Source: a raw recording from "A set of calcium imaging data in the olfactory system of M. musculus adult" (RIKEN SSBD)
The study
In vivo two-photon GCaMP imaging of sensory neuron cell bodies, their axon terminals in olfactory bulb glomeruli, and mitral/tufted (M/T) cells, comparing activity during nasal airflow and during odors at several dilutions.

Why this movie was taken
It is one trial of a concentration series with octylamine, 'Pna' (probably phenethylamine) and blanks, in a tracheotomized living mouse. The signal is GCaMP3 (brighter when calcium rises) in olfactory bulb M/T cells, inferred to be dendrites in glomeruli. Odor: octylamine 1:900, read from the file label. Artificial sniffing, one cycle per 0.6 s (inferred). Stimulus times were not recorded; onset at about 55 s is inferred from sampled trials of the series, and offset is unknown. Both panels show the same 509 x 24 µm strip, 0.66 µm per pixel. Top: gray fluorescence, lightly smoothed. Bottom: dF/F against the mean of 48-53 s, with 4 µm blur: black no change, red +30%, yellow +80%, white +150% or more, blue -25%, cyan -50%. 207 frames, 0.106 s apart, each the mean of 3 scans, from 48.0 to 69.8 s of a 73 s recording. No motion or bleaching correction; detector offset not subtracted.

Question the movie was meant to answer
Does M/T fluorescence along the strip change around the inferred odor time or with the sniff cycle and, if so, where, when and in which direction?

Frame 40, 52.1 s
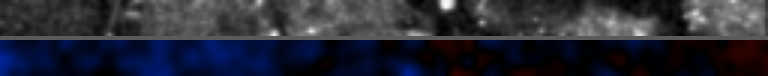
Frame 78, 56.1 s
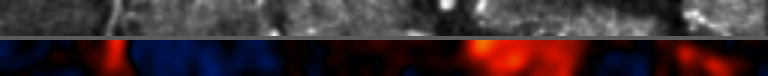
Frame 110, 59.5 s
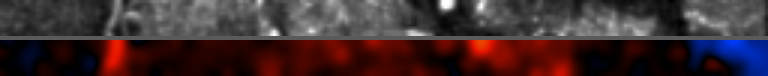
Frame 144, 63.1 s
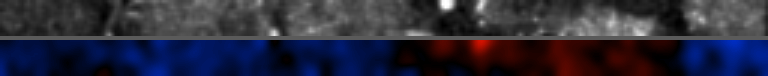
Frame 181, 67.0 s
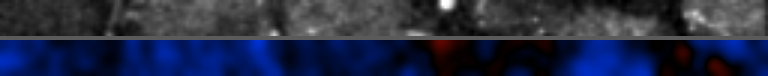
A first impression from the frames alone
Delayed suppression with loss of the airflow rhythm, present at 1:900 but reported absent at 1:100. The neuropil is near baseline during the first two odor sniffs (55.4-56.1 s), sinks from about 56.7 s, and is clearly low in every sampled frame from 57.3 to 61.0 s, by about 15-20% according to earlier measurements, with sniff swing cut to about a third. The delay of more than a second after neighbouring excitation is slow for direct interneuron inhibition, though GCaMP3 decay and accumulating inhibition could produce it. The blank and the 1:100 trial reportedly lack it. Inference: weak odor recruits lateral or presynaptic inhibition that direct drive offsets at higher dose; reduced receptor input is equally possible.

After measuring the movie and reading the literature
Weak odor slowly dims one smell-processing unit
In one trial with a weak odor, the signal from one smell-processing unit of a mouse's brain held near its resting level for about a second, then fell by about 30% and lost most of its breathing-locked flicker; this did not happen in the one trial with a stronger dose, so whether dose is the reason is untested.

What cannot be tested comes first. There is one trial per dose, so the dose dependence is a comparison of single trials. Axial focus was not tracked, and receptor input was not imaged with this signal, so cause and site stay open.

What is seen, in 1 of 1 octylamine 1:900 trials: a dendrite crossing the endmost glomerulus brightens at about 55.1 s while surrounding neuropil stays near baseline for two sniffs. The neuropil then falls to about -30% by 58-61 s, and its sniff swing drops from 15% to 4%. In the blank the same pixels never change by more than 9% between adjacent windows and keep their rhythm, although they drift to -15% late. The drop is larger than first reported and outlasts 61 s.

Delay. With equal fit windows, decline starts at 56.4 s, against 55.0-55.15 s in 3 of 3 suppressed trials of the adjacent glomerulus; half-fall is 57.1 against 55.4-55.7 s. Slow indicator decay alone is therefore insufficient. A model in which early excitation hides immediate loss fits worse but has fewer parameters. The delay is not peculiar to weak odor: two left regions at 1:100 begin at 56.6 and 57.6 s.

Nature. In 7 of 8 region-trials with clear rhythm loss, the mean falls 2.6-3.3 times the amplitude loss, near what removal of a sniff-driven calcium train would give. The exception is this same glomerulus in Pna 1:8100, which loses rhythm with little mean change, perhaps because an excited dendrite fills in. No extra tonic inhibition is needed, but none is excluded. Published paired imaging favours reduced glutamate input in most suppressed M/T signals (PMC8059884).

Dose. The weaker dose has the lower rhythm in 2 of 2 odors here, but the delayed mean drop appears in only 1 of 2. The adjacent glomerulus shows the opposite order in 2 of 2. Baseline rhythm also differs almost twofold between trials. Neighbouring excitation does not settle lateral inhibition: it is higher at 1:900 early and at 1:100 late.

Context. The nearest paper opened, PMC11908152, describes M/T glomeruli suppressed at low and excited at high dose, 92 of 915; biphasic responses are also published. The probable source paper could not be opened. What remains new is one delayed, low-dose loss of airflow rhythm, which needs randomized repeats before it means more. I score it a new case of a known kind.

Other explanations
1. Trial state or drift (0.3) for the 1:900 versus 1:100 difference. For: baseline sniff amplitude in this mask is 16.3% (blank), 8.7% (1:100), 13.9% (1:900); 1:900 declines before odor; the blank drops 15% late; another glomerulus (columns 50-92) gains 30% in the blank. Against, for the drop itself: blank window pairs never fall more than 9% and keep rhythm.

2. Masking at 1:100 by processes of the excited dendrite (0.35, overlaps the main account). For: Pna 1:8100 loses rhythm with little mean drop. Against: at 1:100 the far corner keeps a 7.5% rhythm.

3. Early excitation hiding an immediate loss of drive (0.2 for the delay). This model fits worse than a free-onset loss (rms 0.037 against 0.024 far, 0.036 against 0.022 whole mask), but the free model has one more parameter and its slow excitation term is poorly constrained.

4. Slow indicator alone (0.05). Against: the adjacent glomerulus falls at 55.0-55.2 s.

5. Motion or focus (0.05). Against: dendrite up while neuropil falls, no lateral shift. Axial position not measured.

6. Simple lateral inhibition following neighbour excitation (0.15). Columns 156-190 are more excited at 1:100 at 57.3-61 s (59.3 versus 44.0%), where the endmost glomerulus is spared; but in the first 1.6 s they are more excited at 1:900 (68.3 versus 56.8%), so this is not excluded.

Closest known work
Nearest: PMC11908152 (opened). Same: M/T glomeruli across about 100-fold concentration, including a class suppressed at low and excited at high dose (92 of 915 categorized). Differs: awake, GCaMP6f, other odors; here 1:100 neuropil is near baseline, not excited; airflow rhythm and delay not treated in passages read.

PMC8059884 (opened). Same: M/T glomeruli, biphasic glutamate responses in 3.5% of glomerulus-odor pairs, dynamics vary with dose; suppressive calcium nearly always with a glutamate drop. Differs: no low-dose-only loss of clean-air rhythm in passages read.

PMC6597857 (opened). Same: artificial inhalation, M/T suppression, whose detection depends on baseline activity. Differs: 0.25 Hz, no dose comparison in passages read.

PMC7335155 (opened): receptor-neuron mixture antagonism, indirect. Inagaki 2020 was not found in an open search.

Left as new: one glomerulus-trial in which low dose, after about 1.3 s, removes airflow rhythm that the one higher-dose trial keeps.

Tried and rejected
Lateral motion, duplicated frames, saturation and colour mapping do not explain it. Could processing have made it? The 3-scan averaging and smoothing can shrink sniff swings slightly and blur onsets by a few tenths of a second, but act equally on all regions and trials, so cannot create a local 30% drop or a 1.3 s lag. The unknown offset changes size only: using the 1st percentile as offset gives -35.6%. The excerpt (48-69.8 s) hides full recovery. No bleaching correction: slow drift contributes to the late level. A strip samples only part of the glomerulus.

Corrected: my unequal fit windows (rerun); the claim that columns 156-190 are simply more excited at 1:100 (true late, false early). Rejected: '15-20%'; an end at 61 s; a flat blank; 'weak odor suppresses more' as a general rule (adjacent glomerulus -30.8% at 1:100, -5.1% at 1:900); delay as special to weak odor (left regions at 1:100 start at 56.6 and 57.6 s). A first motion script failed, replaced in a check. Phase was not compared across trials: no common sniff clock.

